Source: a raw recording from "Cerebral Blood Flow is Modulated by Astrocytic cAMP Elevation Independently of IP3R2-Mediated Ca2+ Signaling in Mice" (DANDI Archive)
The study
The authors ask whether a rise in astrocyte cAMP changes brain vessel diameter, and whether that needs calcium release through IP3R2. bPAC, a bacterial enzyme that makes cAMP under blue light, is expressed in mouse cortical astrocytes by AAV. Control mice and IP3R2 knockouts are comparisons.

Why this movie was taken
One of many recordings of light-stimulated mice, not chosen for what it shows; it may be uneventful. Awake female bPAC mouse, 12 weeks; the metadata name an Itpr2 mutant strain, but whether this animal is a knockout is not stated. Somatosensory cortex from above, one-photon macroscope. Albumin-mScarlet labels plasma, so surface vessels are bright. Left: fluorescence. Right: smoothed change from the first 14 s, -5% (black) to +5% (white), mid-grey none. Bright lines along both walls mean widening, dark lines narrowing, one of each movement. Blue light at 14.2-15.2 s; dimming of all vessels during it is light leak. Excerpt 0-89.4 s, 0.6 s per frame (3 raw frames averaged). Sideways shifts corrected, broad brightness changes divided out; slow, even vessel brightening can come from background bleaching. Scale not recorded.

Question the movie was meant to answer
Does the diameter of surface vessels change after the blue-light pulse, and if so in which vessels, in which direction and when?

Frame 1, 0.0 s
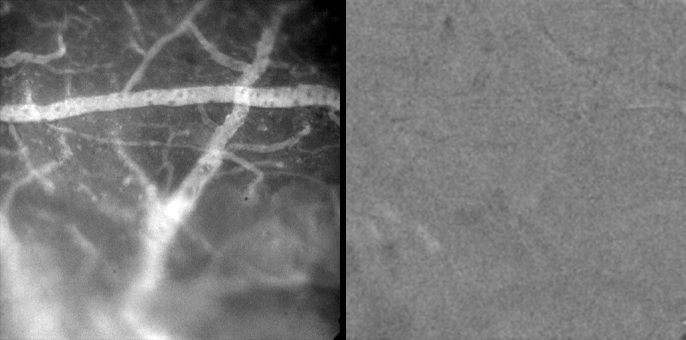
The pial vessels on the surface of the somatosensory cortex carry blood over the brain and connect to the tissue beneath through penetrating branches. Albumin-mScarlet fills the plasma, so each bright band reports a lumen, not the wall. A long vessel of nearly even calibre runs across the cortex and overlaps an oblique vessel that joins a side branch in a wide trunk; thinner branches spread between them. Which are arterioles and which venules cannot be settled from shape alone, though that matters: arterioles are wrapped in contractile smooth muscle and set most active diameter changes, while venules mostly follow passively.

Astrocytes, unseen here, cover vessels inside the cortex with their endfeet and can release signals that relax or constrict mural cells. Blue light will make bPAC raise their cAMP, testing whether this alone changes vessel tone; if the animal lacks IP3R2, it would also test whether that calcium release is needed.

At present the vessels are at resting tone in an awake mouse. The change map is almost uniformly grey, with no paired wall lines along the large vessels. A faint one-sided line along the long vessel and pale patches over the blurred tissue probably reflect small movements or spontaneous fluctuation, the background against which any response must stand out.

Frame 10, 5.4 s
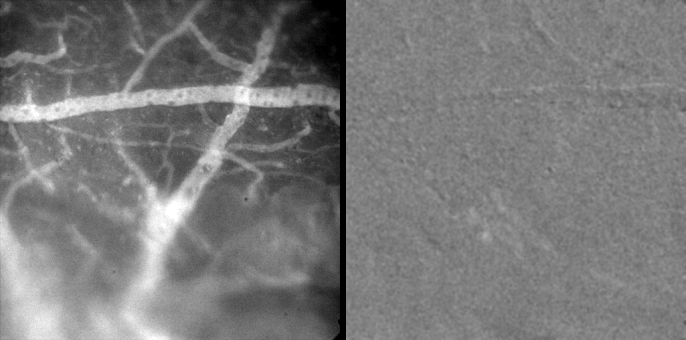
The long vessel narrows briefly and recovers before any blue light, so this is spontaneous tone change, not a bPAC response. Faint dark lines along its walls at 1.2 s become a clear pair by 2.4 s, persist at 3.6 s and are gone by 4.8 s. Its thin lower branch and the branch above it darken at the same time, while the oblique trunk shows only a weak, diffuse change around 3.6 s.

That selectivity suggests the long vessel and its branches are arterioles, whose smooth muscle probably contracted and relaxed together; the oblique trunk is more likely a venule. In awake mice, pial arterioles are known to fluctuate over seconds with arousal, movement and intrinsic vasomotion, though which acted here is unknown. A small focus shift could contribute, but should mark both large vessels similarly.

At 5.4 s, a bright line on one wall with a dark one opposite indicates slight displacement, not widening. Any light response must exceed or outlast this spontaneous change.

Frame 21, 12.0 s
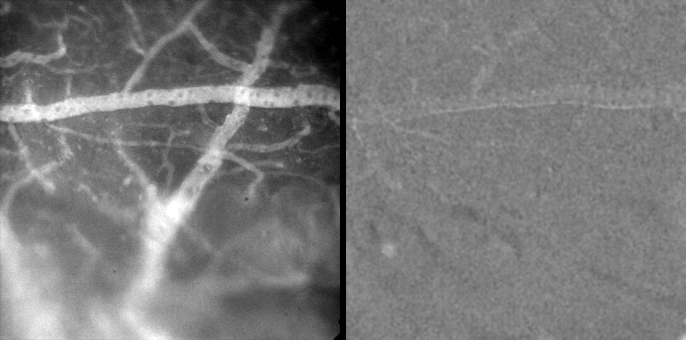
Still before any blue light, the long vessel and its branches fluctuate again. Its walls form a dark pair at 7.8 s, when it is about 1-2% narrower, then a bright pair at 8.4 s, when the thin lower branch and the branch above also brighten; the widening peaks near 2% at 9.0 s. A swing of 2-3% within 0.6 s is quick but not out of reach for arteriolar smooth muscle, which in other work begins to narrow a vessel within about 0.3 s of being driven directly (PMC9481242). A pressure pulse from the heart, breathing or movement may still contribute. The oblique trunk changes faintly in brightness in the opposite sense, but its calibre stays within about 1%, which again favours a tone change in one connected arteriolar tree over a focus shift shared by the field. The arteriole-venule assignment remains tentative.

From 9.6 to 12.0 s the vessel hovers up to about 1% above its average calibre, dipping back to it at 11.4 s; the lower wall brightens most, the upper only faintly, and the branches brighten again at 12.0 s. This fits slight spontaneous relaxation plus some displacement. Because the reference includes the earlier narrowing, the vessel is probably just above its average calibre as the pulse approaches.

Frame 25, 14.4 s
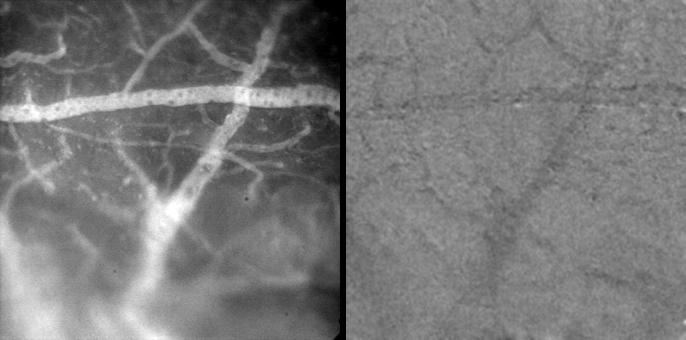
The long vessel completes its spontaneous widening and returns to average calibre just before the light. Both walls brighten as a clear pair at 12.6 s, along with the thin lower branch and the branch above it, then fade at 13.2 s and are nearly gone by 13.8 s. The shared timing still fits arterioles relaxing and regaining tone together, though focus or pressure may contribute. The oblique trunk shows only a faint brightening, too weak to separate from noise or slight movement. The vessel therefore does not enter the pulse widened, as I had predicted, but close to baseline.

At 14.4 s the blue light is on, and bPAC in the astrocytes should be starting to make cAMP, which is not visible here. All vessels dim across their lumens, the oblique trunk most visibly; this is light leak, not constriction. Patchy bright and dark marks at the long vessel's walls suggest slight displacement, so no vascular response can be read yet.

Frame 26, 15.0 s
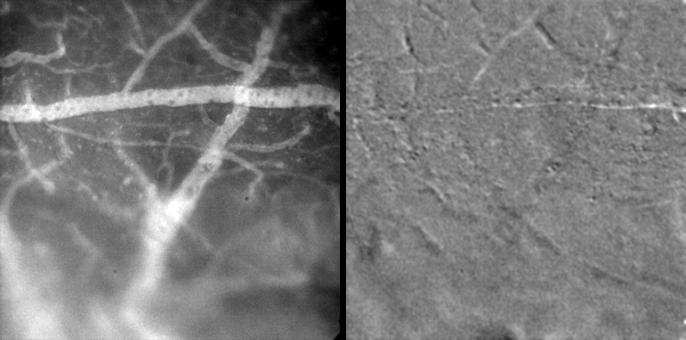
The long vessel probably starts to widen here, while the brain shifts slightly and unevenly under the window. Between the rising branch and the crossing both walls move outward by a similar amount, about 2% of the calibre, which is no more than in its earlier swings. Beyond the crossing with the oblique trunk, the lower wall carries a sharp bright line while the upper wall moves little, so displacement accounts for much of that stretch. Several smaller vessels are bright on one side and dark on the other, including the connecting branch that slopes toward the trunk, as displacement produces. The rising branch brightens along its length and is slightly wider, so it may be relaxing with its parent.

The awake mouse may have moved or been startled by the light, though this could equally be chance. Less than a second after light onset is probably too early for astrocyte cAMP to alter a pial vessel through signals to smooth muscle. The trunk's broad dimming has partly gone, consistent with light leak ending rather than a vessel recovering calibre.

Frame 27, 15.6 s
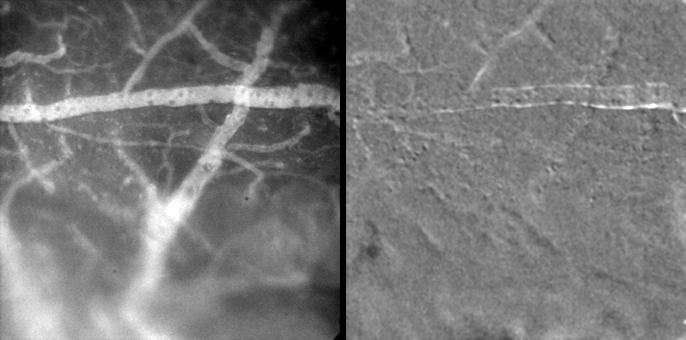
The long vessel is now widening, 1.4 s after light onset, by more than twice any swing seen before the pulse. From near the rising branch to beyond the crossing with the oblique trunk it gains about 5-6% in calibre, and both walls carry bright lines; the opposite part of the vessel gains only about 2%. The rising branch brightens along its length and the thin lower branch more faintly, while the trunk shows no paired lines and no gain in calibre. This again fits arteriolar smooth muscle relaxing, with a venule not yet following. The stronger lower wall beyond the crossing shows that some shift remains on top of the widening.

The cause is open, but bPAC is not needed for it: in a control mouse of the same study an arteriole-like vessel and its branches widen strongly at the same moment. Arousal or movement provoked by the flash is one candidate, since running dilates pial arterioles in this cortex with a latency near 0.6 s (PMC7556878). A direct relaxing effect of blue light on smooth muscle is another, reported in mice without light-sensitive proteins (PMC5290324). Earlier swings faded within seconds, so persistence is the next test.

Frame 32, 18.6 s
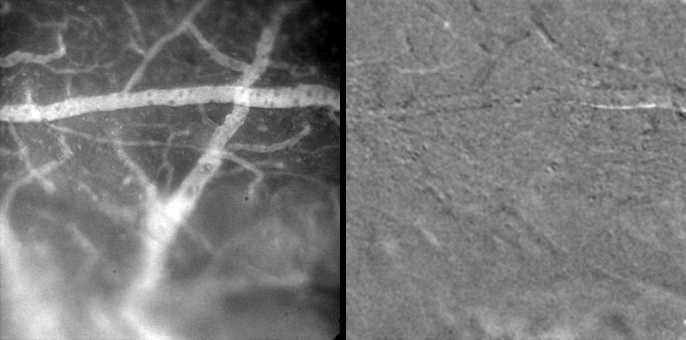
The long vessel reaches its widest at 16.2 s, 2 s after light onset, and then loses most of the gain, so the arteriolar muscle has probably relaxed briefly and regained tone. It is about 5-6% wider at 16.2 s between the rising branch and beyond the crossing, 1-3% wider at 17.4 s and close to average by 18.6 s, with about 1% left beyond the crossing. The rising branch fades with it and turns faintly dark by 18.6 s, when faint dark lines also flank the stretch before it, now about 2% narrower than average. The oblique trunk never shows a clear pair.

A bright line remains only on the lower wall beyond the crossing, while the upper wall there has moved inward. With the connecting branch still bright on one side and dark on the other, residual displacement accounts for much of that line.

This widening is larger than the swings before the light but nearly as brief. In a control mouse of the same study a widening of similar timing also fades within about 3 s, so arousal, movement or a direct effect of the light explains it better than astrocyte cAMP. A slower bPAC effect remains possible, as cAMP signalling and its downstream steps can take many seconds.

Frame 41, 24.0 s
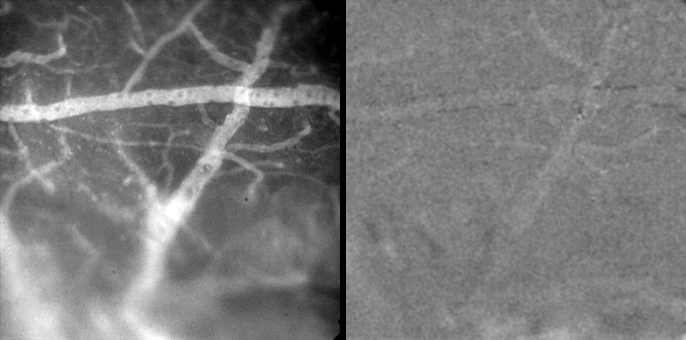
The long vessel now narrows and briefly recovers, so its muscle probably contracted past resting tone after the widening and then relaxed again. Paired dark wall lines sharpen by 20.4 s on the rising-branch side of the crossing and are strongest at 21.0-21.6 s, when that part is about 3% narrower. They fade through 22.8 s, the vessel is near its average calibre at 23.4 s, and it is about 1% narrower again at 24.0 s. The rising branch darkens at 20.4-21.6 s, and so does the start of the thin lower branch, which again fits a connected arteriolar tree. Beyond the crossing, the upper wall moves inward while the lower-wall bright line shrinks; the net narrowing there is about 2%, with displacement making the two walls look unequal.

This could be an undershoot after the flash response or another spontaneous swing. At 6-8 s after light onset, a bPAC contribution is possible, but the narrowing is only slightly deeper than the pre-light one.

By 24.0 s the oblique trunk and some small branches brighten faintly across their lumens without clear wall pairs or a gain in calibre, more consistent with background bleaching or a slight focus change than with dilation.

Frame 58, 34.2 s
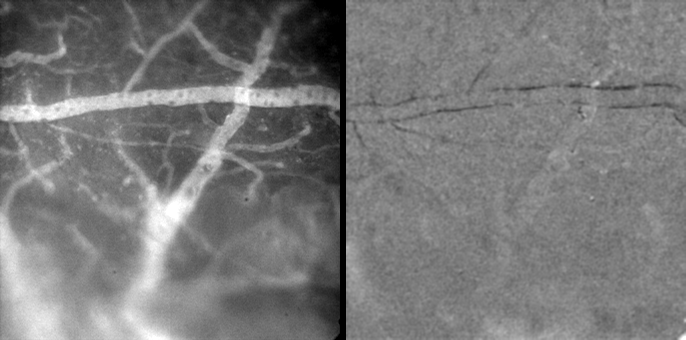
The long vessel has entered a longer-lasting narrowing, so its smooth muscle is probably now holding extra tone rather than just swinging. Dark lines return along both walls by about 24.6-25.8 s, some 10-12 s after light onset, ease at 26.4-27.0 s, deepen to about 3-5% near 31 s, ease again at 33.0 s and are back at that depth at 34.2 s. The near-recovery around 23.4 s was therefore only a pause.

At 34.2 s the rising branch, the thin lower branch and small branches at the vessel's far end also darken, again suggesting a connected arteriolar tree constricting together. The oblique trunk keeps its calibre to within about 1% and shows no dark wall pair, as a venule might behave; that also argues against a focus change shared by the field. The upper wall often changes more, so slight displacement may contribute, but it cannot explain opposite walls moving inward.

This outlasts the pre-light swings, and its delay would suit slow astrocyte cAMP signalling. The direction is not what bPAC regularly produces here, however: arteriole-like vessels in two other bPAC mice of the same study widen for many seconds after the pulse. Slow vasomotion or declining arousal is at least as likely, and nothing here reports calcium or IP3R2.

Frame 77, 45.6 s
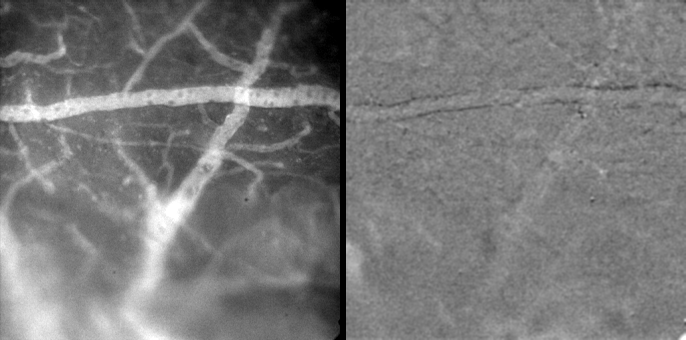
The long vessel stays narrowed throughout, so its smooth muscle is probably still holding extra tone. It is about 4-5% narrower at 36.0 s, 22 s after light onset, with dark lines along both walls for nearly the whole length, and equally narrow at 38.4-39.0 s. It eases to about 1-3% at 40.2 s, firms again to about 3-4% by 41.4 s, and at 45.6 s is still 2-4% narrower with thinner, patchier lines. The thin lower branch darkens, brightens and darkens again at the same moments, and the rising branch brightens with it at 39.6-40.2 s and is dark again at 43.2-45.0 s, so branches and parent loosen and tighten together, as one connected arteriolar tree would.

The oblique trunk brightens diffusely without wall pairs or a change in calibre, which fits bleaching or focus better than a venule dilating. Pale patches beside its lower part at 42.0-43.8 s vanish by 45.6 s and have no clear vascular meaning.

A constriction lasting about 20 s is slower than the earlier swings and leaves room for astrocyte cAMP signalling, but its waxing and waning also fits vasomotion on a slow arousal drift. A focus change is less likely, because the trunk does not follow.

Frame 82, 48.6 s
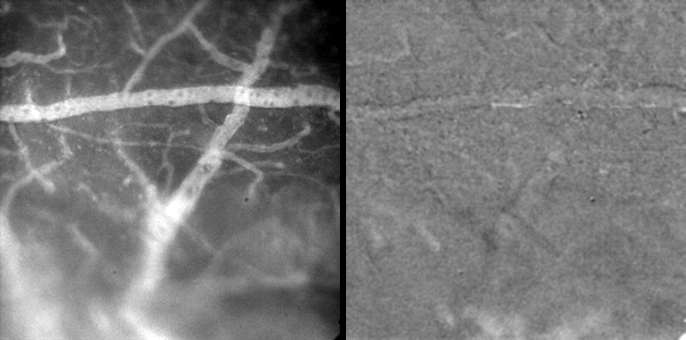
The long vessel regains most of its lost calibre here, so its smooth muscle is probably giving up the extra tone it had held for about 20 s. The dark wall pair is still distinct at 45.6 s, thins from 46.2 s and leaves only faint traces by 48.0-48.6 s, some 34 s after light onset. Those traces persist along the end before the rising branch and on the upper wall beyond the crossing, so recovery looks incomplete.

A bright stretch on the lower wall between the rising branch and the crossing grows from 46.2 to 48.6 s without a bright partner opposite, so it does not show widening beyond baseline. Several branches and the trunk's edge also carry one-sided marks, so slight displacement probably contributes and exaggerates the recovery on that wall.

The trunk still shows no matching wall pair. A slow, reversible constriction could follow astrocyte cAMP signalling fading, but slow vasomotion returning to baseline would look the same.

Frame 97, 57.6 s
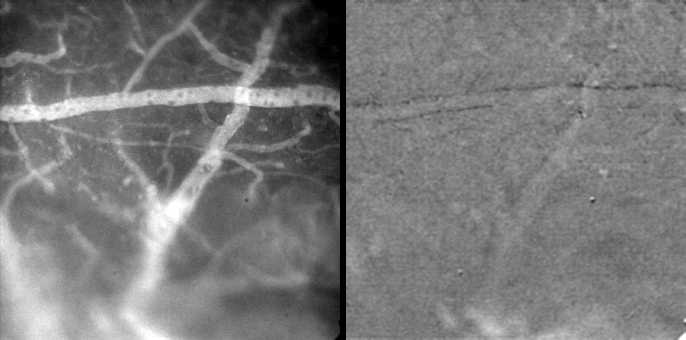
The long vessel regains tone instead of settling at rest, so its smooth muscle is probably swinging around a slightly constricted level. At 50.4 s it is at or just above baseline near and beyond the crossing but still about 2% narrow in the stretch before the rising branch. It narrows to about 2-4% by 52.8-54.6 s with dark lines along both walls on the rising-branch side, almost recovers at 56.4 s, then is 2-3% narrower again at 57.6 s, 43 s after light onset. The thin lower branch brightens at 50.4 and 56.4 s, and its start darkens at 52.8 s, which still fits a connected arteriolar tree. Beyond the crossing the upper wall moves inward much more than the lower one, but the distance between the walls still falls by about 3%, so the narrowing there is real and displacement only makes it look one-sided.

The lower wall's bright stretch begins where its dark line stops, an abrupt handover that suggests slight displacement, not neighbouring muscle acting oppositely.

The recovery by 48.6 s was therefore not the end of the constriction. These swings are as quick as the pre-light ones, which favours vasomotion or arousal, perhaps on top of a slower change. The oblique trunk brightens diffusely without wall pairs, as bleaching could produce.

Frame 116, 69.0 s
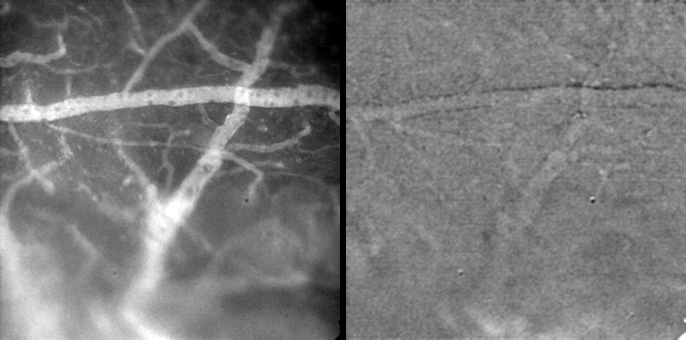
The long vessel settles back into a sustained narrowing, so its smooth muscle is probably holding extra tone again. After a weak spell at 58.2-58.8 s, dark lines firm along both walls on the rising-branch side by 61.2 s and last through 68.4 s, 47-54 s after light onset, when the vessel is about 3-5% narrower along its whole length and deepest at the end of the spell. Beyond the crossing the upper wall is strongly dark and a fainter dark line appears on the lower wall, so the narrowing there now shows on both sides. The unequal walls, and the lower line's abrupt stop before the crossing, still suggest some displacement.

The rising branch is dark for most of this spell. At 69.0 s the parent eases by about 1-2% in one step, and the rising branch and thin lower branch brighten in the same frame, so the tree loosens together.

A hold this steady is unlike the brief pre-light swings. A prolonged astrocyte effect with vasomotion on top would fit, as would slow drift in arousal. The oblique trunk brightens diffusely without dark walls, but its apparent calibre has also drifted down by about 1-2%, so a small part of the long vessel's narrowing may be shared imaging drift.

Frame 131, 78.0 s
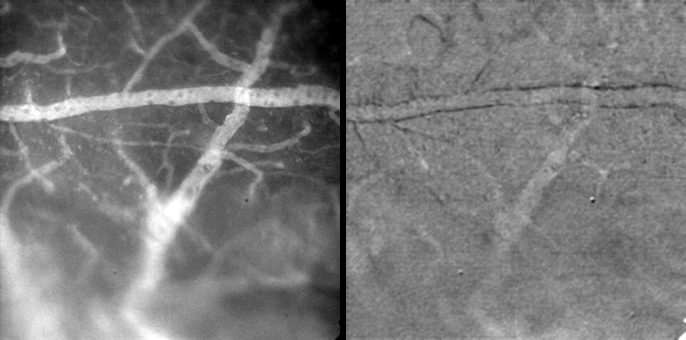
The long vessel constricts again after short relaxations, and by 78.0 s, 64 s after light onset, it is about 5% narrower than before the light, as narrow as at any time so far, so its smooth muscle probably holds at least as much tone as during the earlier hold at 36-39 s. Its dark wall pair is firm at 70.8-71.4 s and nearly fades at 73.2 s as the thin lower branch brightens. It returns at 74.4 s, weakens again at 75.6 s and sharpens through 78.0 s. The rising branch, the thin lower branch and the small far-end branches then darken too, and the branches narrow by several percent, so the arteriolar tree again appears to constrict together.

Both walls are now dark beyond the crossing, and the lower line continues faintly past its former stopping point, so the narrowing there is clearly real and displacement secondary.

The oblique trunk brightens more across its lumen without wall pairs, as bleaching or refocusing could produce. Renewed constriction so late could reflect prolonged astrocyte signalling or slow vasomotion; its waxing and waning argues against a simple decaying cAMP response alone.

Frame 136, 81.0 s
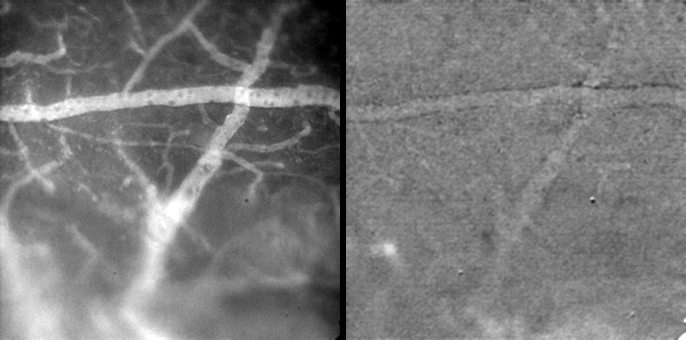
The long vessel gives up about half of its renewed constriction within 3 s, so its smooth muscle probably releases some of the extra tone while staying slightly contracted. It is still about 4% narrower at 78.6 s, about 3% at 79.2 s and 2-3% at 81.0 s, 67 s after light onset, with faint lines left on the lower wall before the crossing and on both walls beyond it.

The rising branch fades with its parent, as a loosening arteriolar tree would. The thin lower branch flips from dark at 78.0 s to bright at 78.6 s while its parent is still narrowed, which is fast for muscle, so a pressure or focus change may add to its relaxation. This peak was brief, unlike the hold at 34-45 s, which favours vasomotion on top of weak residual tone.

The oblique trunk stays diffusely bright without wall pairs. A compact bright patch grows in the blurred tissue from 79.8 s, away from any sharply focused vessel; its origin is unclear.

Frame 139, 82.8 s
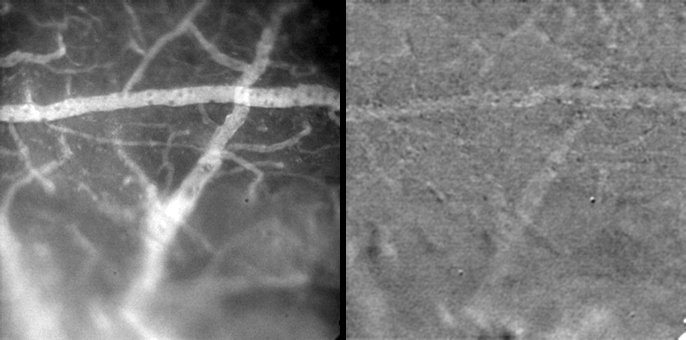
The long vessel returns to about its pre-light calibre near and beyond the crossing by 82.8 s, nearly 69 s after light onset, while the stretch before the rising branch is still about 2% narrower. Its smooth muscle has probably released most of its extra tone, but brain movement makes the final step uncertain. The faint dark wall lines, clearest on the upper wall beyond the crossing, hold through 81.6 s, thin by 82.2 s and are almost gone at 82.8 s. Speckled brightening then runs along the vessel, without the clean bright pair that would show widening beyond baseline.

The rising branch brightens too, as relaxing arterioles would, but small branches elsewhere show bright and dark sides together, so displacement or refocusing, perhaps from breathing or body movement, coincides with the release. The compact bright patch fades sharply at 82.8 s as a dark area appears beside it, making tissue movement its likely cause.

The oblique trunk stays diffusely bright without wall pairs. Only sustained absence of the dark lines would show that the constriction has ended.

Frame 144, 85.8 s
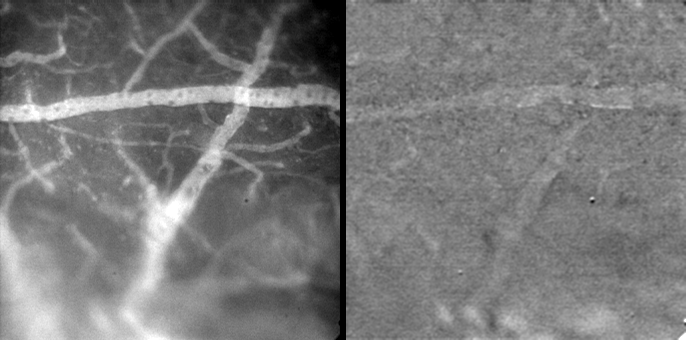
The long vessel widens clearly past its pre-light calibre and then settles back, so its arteriolar smooth muscle probably relaxes briefly. The widening builds from 83.4 s and peaks at 84.6 s, about 70 s after light onset, at 3-4% between the rising branch and beyond the crossing, where both walls move outward by similar amounts; the stretch before the rising branch only regains its baseline. The rising branch brightens most at 84.0-84.6 s and the thin lower branch at 84.6 s. By 85.8 s the branches have faded and about 1-2% of the widening is left, with the far stretch about 1% narrow again.

This swing is larger than the pre-light ones and resembles the widening just after the flash: the same part of the vessel opens most, and the tissue again shifts unevenly, with one-sided marks and a dark-and-bright pair in the blurred tissue that disappears by 85.2 s. With no light now, movement or arousal of the awake mouse is the likelier cause, as locomotion is known to dilate pial arterioles within about a second (PMC7556878); astrocyte cAMP would not explain so brief a swing. The dark wall lines have not returned for about 3 s, but earlier pauses were as short. The oblique trunk still brightens diffusely without wall pairs.

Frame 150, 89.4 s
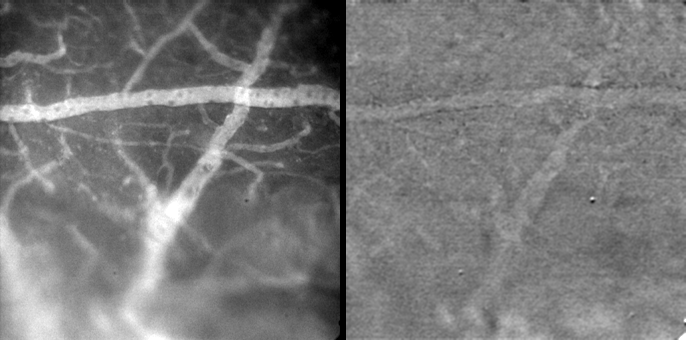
The long vessel stays close to its pre-light calibre near and beyond the crossing for most of this interval, then narrows by about 1%, so its smooth muscle may be regaining tone as the recording ends. The stretch before the rising branch is already about 2% narrow from 86.4 s. The bright lower-wall line beyond the crossing persists through 88.2 s and weakens at 88.8 s. At 89.4 s, 75 s after light onset, it is replaced by a faint dark line on the upper wall there and others before the crossing, clearest on the lower wall. A change this small over two frames cannot be told from a spontaneous swing, but the roughly 6 s pause does not establish that the constriction has ended.

The oblique trunk brightens across its lumen at 88.8-89.4 s without wall pairs, so bleaching or refocusing remains likelier than a venule dilating.

Overall, the probable arteriole widened briefly by 5-6% after the flash, then narrowed by up to about 5%, deepest at 36-39 s and again at 78 s, and waxed and waned between. The brief widening does not need bPAC, since a control mouse shows it too. Delayed astrocyte cAMP signalling could contribute to the narrowing, but vasomotion and arousal explain it as well; any IP3R2 role is untested here.

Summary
Pial arterioles set local blood supply through smooth muscle tone, while venules mostly follow passively. Astrocytes can influence that tone through released signals, and bPAC makes cAMP in them under blue light. The long vessel, probably an arteriole, swung by about 2-3% before the light (narrow at 2.4-3.6 and 7.8 s, wide at 8.4-9.0 and 12.6 s). After the pulse at 14.2-15.2 s it widened by 5-6% at 15.6-16.2 s, lost most of this by 17.4 s, and narrowed by 2-3% around 21.6 s. A longer narrowing ran from about 25 to 46 s, reaching 4-5% at 36-39 s. It then waxed and waned: near baseline at 48-51 s except in the stretch before the rising branch, 3-5% narrower at 61-68 s and about 5% at 78 s, released by 82.8 s, 3-4% wide at 84.6 s, and about 1% narrow at 89.4 s. Its branches changed with it, often in the same frame. The oblique trunk, probably a venule, brightened diffusely without wall pairs. Astrocyte cAMP, calcium and muscle activity were not recorded, so links to them are inference.

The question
Diameter does change after the pulse, in the long vessel and its branches: a brief widening of 5-6% that peaks 2 s after light onset, then narrowing of up to 5%, sustained at about 25-46 s and returning until about 78 s. Paired dark walls at 36.0, 45.6 and 78.0 s show the narrowing best, and paired bright walls at 15.6-16.2 s the widening. The oblique trunk shows no clear response; its apparent calibre only drifts down by 1-3%, mostly late, so a small part of the late narrowing elsewhere may be shared drift.

The brief widening cannot be credited to bPAC, because a control mouse of the same study widens at the same moment and recovers within about 3 s. Arousal, movement (PMC7556878) or a direct effect of blue light on smooth muscle (PMC5290324) could produce it. The cause of the narrowing is not settled. It outlasts the earlier swings, and the trunk did not narrow with it at 25-45 s, so focus drift is unlikely; but the baseline lasts only 14 s, and slow vasomotion or falling arousal would look the same. Arteriole-like vessels in two other bPAC mice widened for many seconds instead, while a second recording from this mouse also shows no clear long widening. Whether that difference reflects genotype, bPAC expression or chance cannot be told here.

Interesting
The long vessel and its branches fluctuate together from frame to frame, before and after the light, while the trunk and the branch connecting to it do not follow. This suggests coordinated arteriolar tone or pressure, possibly linked to arousal. I am fairly sure of the selectivity, but not of its cause. Smooth muscle labelling with pupil and movement tracking, over minutes of baseline, would test it.

The widenings at 16 and 84.6 s look alike: the same part of the vessel opens most, both are brief, and the tissue shifts unevenly under the window in both, yet only one follows a flash. A movement or startle response is a likely common cause, with moderate confidence. The slow narrowing may be a second process, or simple vasomotion; there my confidence is low. Repeated pulses in bPAC-negative and IP3R2-knockout mice, with astrocyte cAMP and calcium sensors and a camera on the animal, would separate these.

Small dark spots in the long vessel's lumen keep their places from 0.0 to 89.4 s, and bright puncta lie in tissue between vessels. The spots could be cells attached to or lying over the vessel; the puncta could be perivascular macrophages that took up labelled albumin, or capillaries seen end-on. Both are guesses. Leukocyte and CD206 labelling with two-photon imaging would identify them.

